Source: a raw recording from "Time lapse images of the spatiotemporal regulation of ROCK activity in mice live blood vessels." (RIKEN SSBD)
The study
Subcutaneous arterioles of living mice are imaged by two-photon microscopy before and after focal laser ablation, a model of vasospasm. Mice carry FRET biosensors for ROCK, ERK or PKA, or a smooth-muscle calcium sensor; some receive fasudil, hexamethonium, atropine or PBS.

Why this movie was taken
It is one of several recordings from the fasudil (ROCK inhibitor) group; the drug was presumably given beforehand, dose unknown. One optical plane, 145 x 36 µm, 37 frames 5.01 s apart, 0 to 182 s. Top: total sensor fluorescence (structure, not activity). Bottom: FRET/CFP ratio relative to baseline, blue 0.8, green 1.05, red 1.3 (higher = more ROCK activity), dim where signal is weak, grey where saturated. Channel identities are inferred. Frames 1-10 are baseline; 11-12 are black; imaging resumes at frame 13 (62 s). Ablation fell in this pause and was not filmed; the saved target is 57% across, 79% down the field. The sensor is not specific to smooth muscle. The ratio is unreliable in burned tissue and flowing blood, and shifts of several percent can reflect focus. No motion or focus correction.

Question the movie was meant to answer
With fasudil given, do vessel shape and the ROCK sensor ratio differ before and after focal ablation, and if so where and when?

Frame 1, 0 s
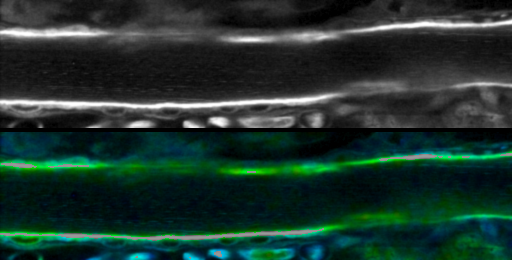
The system is a living subcutaneous arteriole cut lengthwise, with blood running between two walls about 17–20 µm apart. Endothelium lines such a vessel, and smooth muscle cells wrap around it and set its diameter. Calcium drives their contraction through myosin light-chain kinase, while RhoA-activated ROCK sustains it by inhibiting myosin phosphatase. Fasudil blocks ROCK's ATP site, so the test is whether a focal injury to the wall can still trigger constriction and a rise in ROCK activity.

For now the vessel is open and uninjured. Both walls run smoothly with no local pinch, and faint streaks along the dark lumen fit blood cells smeared by flow. The thin bright inner line is probably endothelium, perhaps with elastic lamina. The row of dark-centred ovals just outside it fits circumferential smooth muscle cells seen end-on, though the sensor cannot confirm their identity. Brighter cells of unknown type lie beyond. The future target sits on the wall beside these cells.

The ROCK sensor reads mostly near its reference level along the wall and somewhat lower in several outer cells, with no hot spot at the target. Because the ratio is scaled to baseline and the brightest wall is saturated, this does not show how completely fasudil has inhibited ROCK.

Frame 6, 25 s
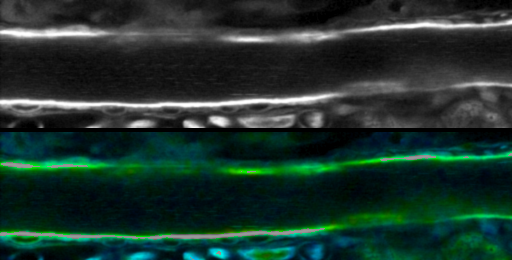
The arteriole holds a steady diameter through these 25 seconds, so its smooth muscle is neither contracting nor relaxing enough to move the wall. The two walls stay the same distance apart, and the ovals beneath the endothelial line keep their shape and spacing. Streaks in the lumen change from frame to frame, which fits continuing blood flow. Slight ripples in the wall come and go, probably from pulse or breathing rather than muscle tone.

The ROCK sensor also stays level in the wall and outer cells. A brief rise on the wall opposite the ovals at 10 s is gone by the next frame, so it is within the noise.

Many arterioles show rhythmic vasomotion, but none is visible here. Fasudil could favour this quiet state by leaving myosin phosphatase active, though an untreated resting vessel might look the same. The calm does give a stable reference: a sustained local narrowing or ratio change after ablation would stand out from it.

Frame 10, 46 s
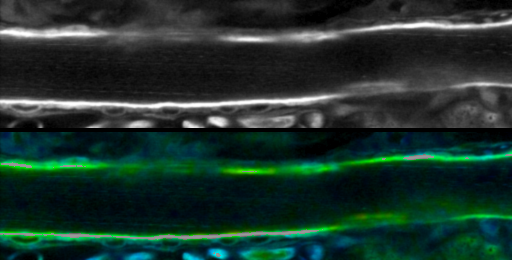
The arteriole stays at rest through the last baseline frames. Its walls keep their spacing, the ovals under the endothelial line keep their shape, and short streaks still change within the lumen as blood flows. Smooth muscle tone is therefore steady over about 45 seconds, with no slow drift or vasomotion that could later pass for a response to injury.

ROCK sensor readings also hold level along the wall and in the outer cells. One outer cell beside the future target reads slightly higher at 30 s and then returns. The hazy wall segment about 20 µm beyond the target shows a few higher spots at 40 and 46 s, but these are small and lie in blurred, weak signal, so they probably reflect noise or focus rather than ROCK activation.

Steady diameter and a flat ratio would fit a fasudil-treated vessel or an untreated one at rest; only the response to ablation can begin to test the drug's effect, and only against untreated recordings.

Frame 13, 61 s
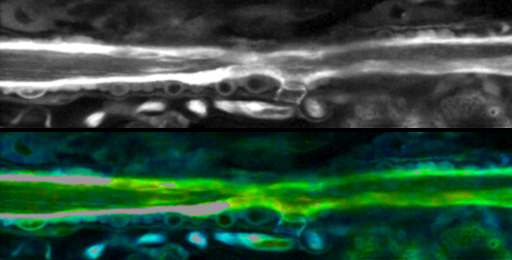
The arteriole has narrowed hard during the 15 s pause that included the ablation, most likely because its smooth muscle contracted, perhaps helped by a loss of pressure. The distance between its walls falls from about 20 to 11 µm or less on the oval side and from about 17 to 8–9 µm on the other, and only a few micrometres remain beside the lesion. Tissue farther out remains recognizable, so a focus shift is unlikely to explain all of this. The ovals under the endothelium are rounder and thicker, as smooth muscle cells become when they shorten around a vessel. Lengthwise lines now run inside the narrowed lumen, probably the inner lining thrown into folds, and outer cells are drawn inward with the wall.

At the target, the wall is notched over a thin-walled pocket, probably damaged tissue.

The ROCK sensor ratio is several percent higher along parts of both walls near the constriction and along the wall beyond the target, but not clearly in the ovals. The elongated outer cell next to the lesion also reads slightly above its baseline. Saturation, burning and wall movement limit these readings.

Fasudil has therefore not abolished the narrowing. Injury-induced calcium entry acting through myosin light-chain kinase could drive it, as could incompletely inhibited ROCK.

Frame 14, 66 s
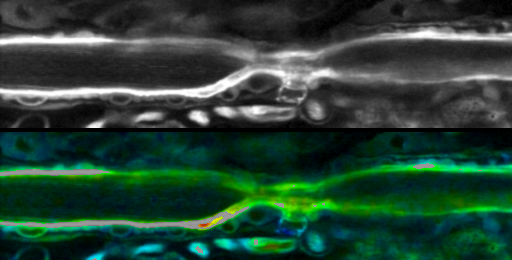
The arteriole has reopened on both sides of the injury within 5 s but stays pinched at the lesion, so a widespread narrowing has become a focal one. The walls move apart from about 11 to 15 µm well away from the target on the oval side, the distance roughly doubles nearer to it, and it grows by about half beyond the lesion. Only a few micrometres remain at the throat. The wall thins, the ovals flatten, the lengthwise folds smooth out and outer cells move outward, which fits smooth muscle giving way to blood pressure. Pressure backing up behind the throat could help, though flow direction is unclear.

So fast and wide a recovery means either that the flanking contraction was brief or that part of the narrowing was a passive response to lost pressure.

The ROCK sensor ratio eases along the reopened walls. A high patch at the bend beside the throat borders saturated signal, so it is not secure evidence of activation. Calcium-driven contraction or damaged, stiffened tissue could hold the throat shut.

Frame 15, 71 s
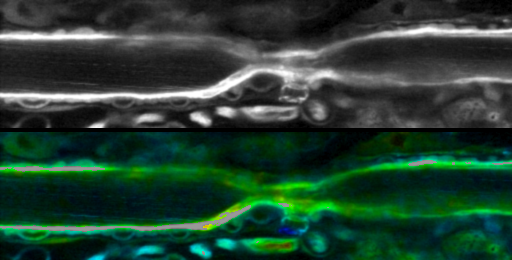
The arteriole keeps reopening on both sides of the lesion, though more slowly, while the throat stays only a few micrometres wide. The distance between the walls grows from about 15 to 17 µm well away on the oval side and by about 2 µm beyond the lesion, still short of baseline. The distant ovals flatten further against the widening wall, as relaxing or stretched smooth muscle cells would. Streaks on the oval side fit blood moving or refilling, which favours a returning pressure as one cause; they cannot show how much passes the throat. Fasudil may help by leaving myosin phosphatase active, but that needs untreated vessels for comparison.

The ROCK sensor stays near reference along the reopened walls, and the high patch at the bend eases. Outside the wall it rises. The elongated outer cell next to the lesion climbs further, and nucleated cells across the vessel, tens of micrometres from the target, now read well above their baseline without brightening much. The small outer cells beside the elongated one change little. Because cells far from the target respond, direct laser damage cannot explain the whole rise; a signal spreading from the injury or the mechanical pull of the narrowing could. The low reading in the burned pocket is unreliable.

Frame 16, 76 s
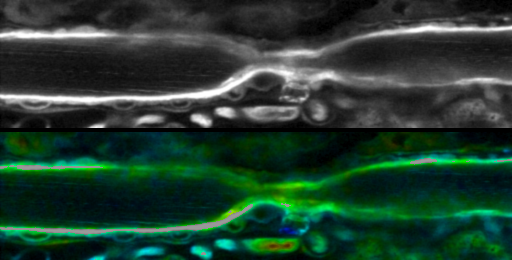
The arteriole continues to refill and dilate away from the injury, nearing its resting width on the oval side, while the lesion still holds its throat to a few micrometres. The walls there stand about 18 µm apart, up from 17 and against roughly 20 at baseline, mostly because the oval-side wall moves outward. Beyond the lesion the vessel gains only about 1 µm. The opening ends at a steep shoulder beside the throat, so whatever resists pressure is confined to the injured segment: calcium-driven contraction in a few smooth muscle cells, or stiff or swollen damaged wall. Clearer streaks on the oval side support blood motion there, though not flow through the throat.

The ROCK sensor stays near reference along the reopened walls. The high patch at the bend shrinks, but saturation now covers part of it. Outside the wall, the elongated cell beside the lesion is still climbing while keeping its outline, and the distant nucleated cells across the vessel are at or near a peak. Activation is therefore more visible in the surrounding tissue than in the vessel wall, although the sensor cannot name these cells.

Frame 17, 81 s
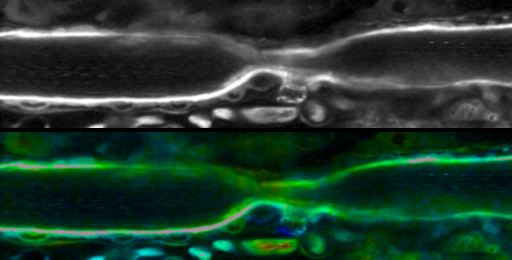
The arteriole has nearly regained its resting width far from the injury on the oval side, but it is less recovered beyond the lesion, and the throat still spans only a few micrometres. On the oval side the walls gain another half micrometre or so, to 18.5–19 µm. Well beyond the lesion they gain slightly more but remain 1–2 µm short of baseline, and the stretch just past the throat is still far narrower than at rest. Constriction is thus graded, fading with distance from the injury. The slowing recovery of the far wall fits an approach to balance between blood pressure and remaining muscle tone. Short bright streaks now also appear beyond the lesion, which suggests blood motion on that side, though not its route or direction.

The throat has widened by half a micrometre at most. The large swollen-looking oval beneath its arch barely changes shape, so the cell may be held contracted or be damaged.

The ROCK sensor's high patch at the bend has gone, making sustained activation there unlikely. The opposite throat wall reads about what it did before injury, so no rise spreads along the vessel. The elongated outer cell is still climbing, and distant cells across the vessel remain raised.

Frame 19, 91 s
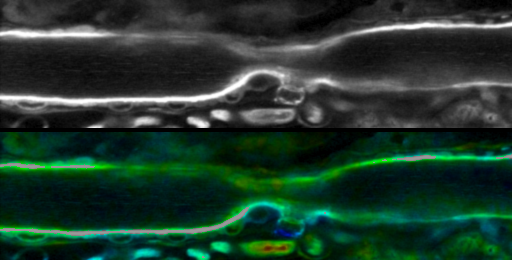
The pinched throat has begun to yield, so the injured segment is not locked shut. Over 10 s it widens gradually, by about 1–1.5 µm, mainly as the wall opposite the lesion moves outward and its sharp kink rounds into a smooth curve. The stretch just beyond the lesion opens even faster, by about 2 µm, while the far oval side pauses roughly 1–2 µm short of its resting width. Reopening has therefore moved inward from the flanks to the injured segment and its far shoulder. Returning pressure probably stretches smooth muscle there as contraction fades; fasudil could help by sparing myosin phosphatase, but passive stretch would look similar. The large oval keeps its dark, swollen shape.

The ROCK sensor reads lower along the arch and the wall stub just past the burned pocket, which fits falling activity but could reflect damage or focus. The distant cells across the vessel are falling back, so their response was brief. The elongated outer cell stays high, the round cell on the other side of the lesion has risen from low to about reference, and tissue just outside the opposite throat wall reads slightly raised.

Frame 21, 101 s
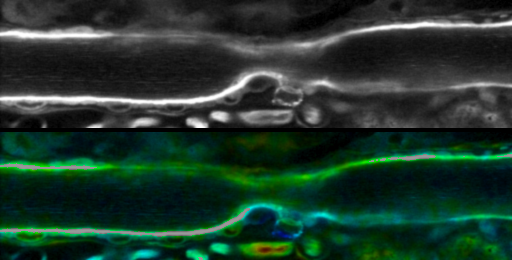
The injured throat keeps opening at an even pace, gaining about another 1–1.5 µm over 10 s to reach roughly 6 µm. The shoulder just beyond it gains nearly 1 µm, while the far flanks hold still, with the oval side still 1–2 µm narrower than at rest. Both throat walls now yield: the wall opposite the lesion moves outward and the arch on the injured side sinks slightly. The large cell beneath that arch becomes a little flatter. It fits a smooth muscle cell relaxing or being stretched, though a damaged cell could deform passively too. The burned pocket shifts slightly with the arch but stays the same size, so the wall moves around the damage rather than repairing it.

The ROCK sensor reads about its pre-injury level in the opposite throat wall, with a thin, faint rise in tissue on its outer side. The arch falls further below reference, and the large cell's dim interior reads lower, too weak to trust. Opening therefore proceeds without a rise in ROCK activity at the throat. The elongated outer cell stays high while the vessel widens, so its signal does not track diameter.

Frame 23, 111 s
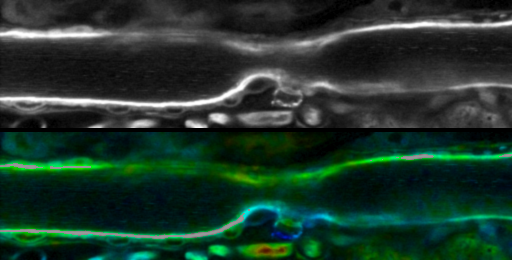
The injured throat is still opening, now a little more slowly: it gains roughly 1 µm in 10 s to reach about 7 µm. The oval side also starts to widen again after a pause of about 20 s, gaining around 1 µm along the stretch nearer the lesion. A throat that lets more blood and pressure through could cause both changes, as could fading muscle tone. Both throat walls yield again: the opposite wall straightens outward, and the arch sinks as the large cell beneath it flattens slightly. Diameter alone cannot separate relaxing smooth muscle from stretch by blood pressure. Fine streaks appear on both sides of the lesion, so blood is probably moving along both segments. The burned pocket keeps its size, with no visible repair.

The ROCK sensor reads low along the arch and lower still on the wall stub past the pocket, so reopening there is not accompanied by rising ROCK activity, though burning limits that reading. The opposite shoulder shows a faint raised patch in hazy wall, where such spots have come and gone before. The elongated outer cell stays high. Its small neighbour has climbed steadily to about reference, as the round cell across the lesion did earlier, so the outer response is strongest in one cell but not confined to it.

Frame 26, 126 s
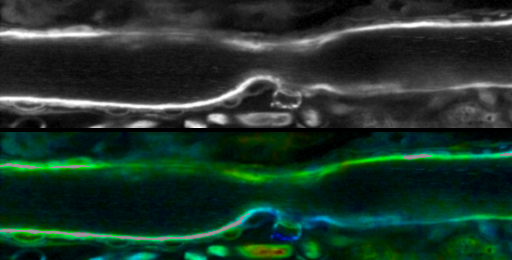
The injured throat keeps opening, more slowly than before: it gains about 1 µm in 15 s, reaching roughly 8 µm. The arteriole around it widens too. The oval side nearer the lesion regains its resting width, and the shoulder beyond the lesion gains about another micrometre, so the whole segment is still dilating together. The opposite throat wall moves outward a little, and the arch sinks as the large cell beneath it flattens slightly. The slowing suggests that the injured segment is approaching a balance between blood pressure and the tension left in its wall, whether from residual smooth muscle contraction or from stiff, damaged tissue. Faint haze over the broken wall above the pocket shows at 116–121 s and is gone at 126 s, so no lasting platelet plug is visible in this plane.

The ROCK sensor reads its pre-injury level along the opposite throat wall, and the faint shoulder patch is gone by 116 s, so it was not sustained activation. The arch and wall stub remain low. The elongated outer cell stays high, and its small neighbour holds near reference, with no spread to the vessel wall.

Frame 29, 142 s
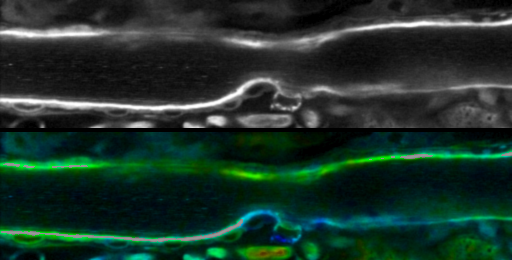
The injured throat is still giving way slowly: it gains about 1 µm in 15 s, reaching almost 9 µm. The rest of the vessel drifts wider by up to about 1 µm, and part of the oval side is now about 1 µm wider than before injury. That overshoot fits smooth muscle losing some resting tone, or higher pressure behind the remaining pinch. At the throat most of the gain comes from the injured side, where the arch sinks; the opposite wall moves less. The arch may therefore be the last place where smooth muscle tension or stiff, damaged tissue resists blood pressure. The burned pocket is carried outward with it and its roof sags slightly, as passive, weakened tissue would. Changing streaks, clearest on the oval side, fit continuing blood motion.

The ROCK sensor stays low along the arch and wall stub. The tissue just outside the opposite throat wall loses its thin rise by 136 s. The slightly high inner patch of that wall is no higher than the same wall read before injury, so it is not evidence of activation. The elongated outer cell remains high without spread to the wall.

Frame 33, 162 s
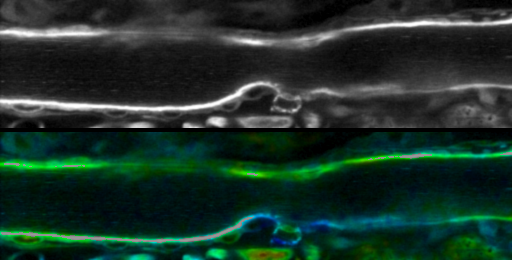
The injured throat is still creeping open, gaining about 1 µm in 20 s to reach roughly 10 µm. The oval flank now changes by half a micrometre or less, with part of it still about 1 µm wider than before injury, while the shoulder beyond the lesion gains a little over half a micrometre. The arch does most of the yielding. It sinks farther than the outer cells beneath it, which move outward only slightly, so most of its descent is local wall deformation rather than tissue drift. The large cell under the arch flattens a little more. This strengthens the view that the remaining resistance lies in the injured-side wall, where blood pressure slowly stretches either smooth muscle that is losing tension or stiff, damaged tissue. The pocket's roof sags slightly without visible resealing.

The ROCK sensor stays low along the arch and wall stub. The opposite throat wall reads at its pre-injury level; its inner patch brightens into saturation from 152 s, as it also did before ablation, which fits the wall returning to its place and focus. The elongated outer cell remains high without spread to the wall, so no rise in ROCK activity accompanies reopening at the arch.

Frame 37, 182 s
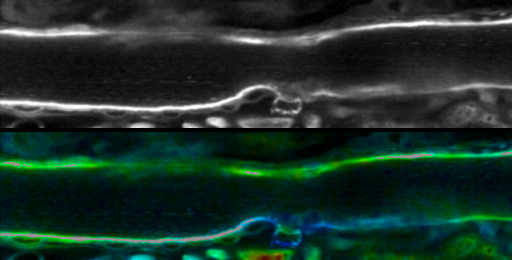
The injured throat is still creeping open as the recording ends, gaining about 1 µm in 20 s to reach about 11 µm. The shoulder beyond it gains nearly as much, while the oval flank scarcely changes, part of it slightly wider than before injury. The arch again does most of the yielding. The pocket's roof sags and flattens it, as weak tissue would.

A soft haze appears over the broken wall and reaches into the lumen, faint at 167 s, weaker at 172 s and clearer at 177 and 182 s. Platelets or other blood cells may be starting to adhere and break away, though leaked debris or out-of-plane tissue is possible, and the movie ends before showing whether it grows.

The elongated outer cell keeps a high core in the ROCK sensor as it is pushed partly out of view, so its brighter look at the end is not a secure further rise. The arch and the wall past the pocket reach their lowest readings, roughly a tenth below baseline.

Overall, ablation was followed by brief widespread narrowing and a slowly resolving focal pinch, without a sustained ROCK rise along the vessel wall. Fasudil's contribution needs untreated vessels to judge.

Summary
A subcutaneous arteriole sets its flow by balancing blood pressure against smooth muscle tone. Calcium drives contraction, and ROCK sustains it by restraining myosin phosphatase, which fasudil should oppose. From 0 to 46 s the vessel rested: walls about 17–20 µm apart, ROCK sensor level near reference. By 61 s, after the unfilmed ablation, it had narrowed widely, to about 11 µm or less on the oval side, 8–9 µm beyond the target and a few micrometres beside it. Rounded ovals, probably smooth muscle cells, and a folded lining fit contraction, though pressure loss may have contributed. The oval side reopened to 18.5–19 µm by 81 s, paused, then widened again from about 106 s until part of it was roughly 1 µm wider than at rest. The stretch just beyond the lesion recovered gradually to 182 s. The throat yielded from about 86–91 s, reaching roughly 8 µm at 126 s and 11 µm at 182 s, through relaxation or passive stretch. The burned pocket showed no repair, and intermittent haze over the broken wall may be early blood-cell adhesion. ROCK readings rose briefly in the wall, then fell along the injured side, while several outer cells rose.

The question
Partly answered. Shape clearly differs: the arteriole is open through 46 s, widely narrowed at 61 s, pinched mainly at the lesion at 66–81 s, and still indented on the injured side at 182 s. The ROCK sensor rises by several percent along parts of both walls at 61 s and at the bend at 66 s, fading by 81 s. The injured wall then falls to about a tenth below baseline by the end; the opposite throat wall stays close to its pre-injury level. Outside the wall, nucleated cells across the vessel rise briefly, peaking at 71–81 s; one elongated cell beside the lesion climbs from 61 s and stays high, and two neighbours rise more modestly. No sustained rise follows the vessel wall. The filming gap, saturation, burning and focus limit the ratio. In the same dataset, one untreated control and one PBS vessel also narrowed at once; the PBS vessel was still narrowed at 190 s, while two of three other fasudil vessels had largely reopened within about 45 s of imaging resuming. Fasudil therefore does not prevent the narrowing and may shorten it, but lesions vary too much for so few vessels to settle this.

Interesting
1. The oval flank largely recovers within about 20 s, the throat takes minutes, and the flank then overshoots. Pressure loss and brief contraction may resolve first, leaving local calcium-driven tone or stiff tissue. The different speeds are clear; the cause is not. Calcium-sensor imaging with simultaneous pressure or flow measurement, with and without fasudil, would test this.

2. The injured-side wall turns low in the ROCK sensor, falling steadily from 66 s and reaching roughly 35 µm beyond the pocket, while the opposite wall does not. ROCK activity may be falling in stretched or injured cells, but bleaching, leakage or focus could mimic it. Low readings near the lesion also appear in control and PBS vessels, so fasudil is not needed for them. A phosphorylation-dead sensor, z-stacks and phospho-MYPT1 staining would help.

3. Outer cells respond in two ways: distant cells across the vessel rise and fall within about 30 s, while the elongated cell beside the lesion stays high. Their distance argues against direct laser damage for the first group, and outer cells also rise in other fasudil vessels. A spreading injury signal or mechanical pull could act on them; I have low confidence that the ratio reports ROCK alone. Cell-type markers, a dead sensor and off-vessel ablation would separate these.

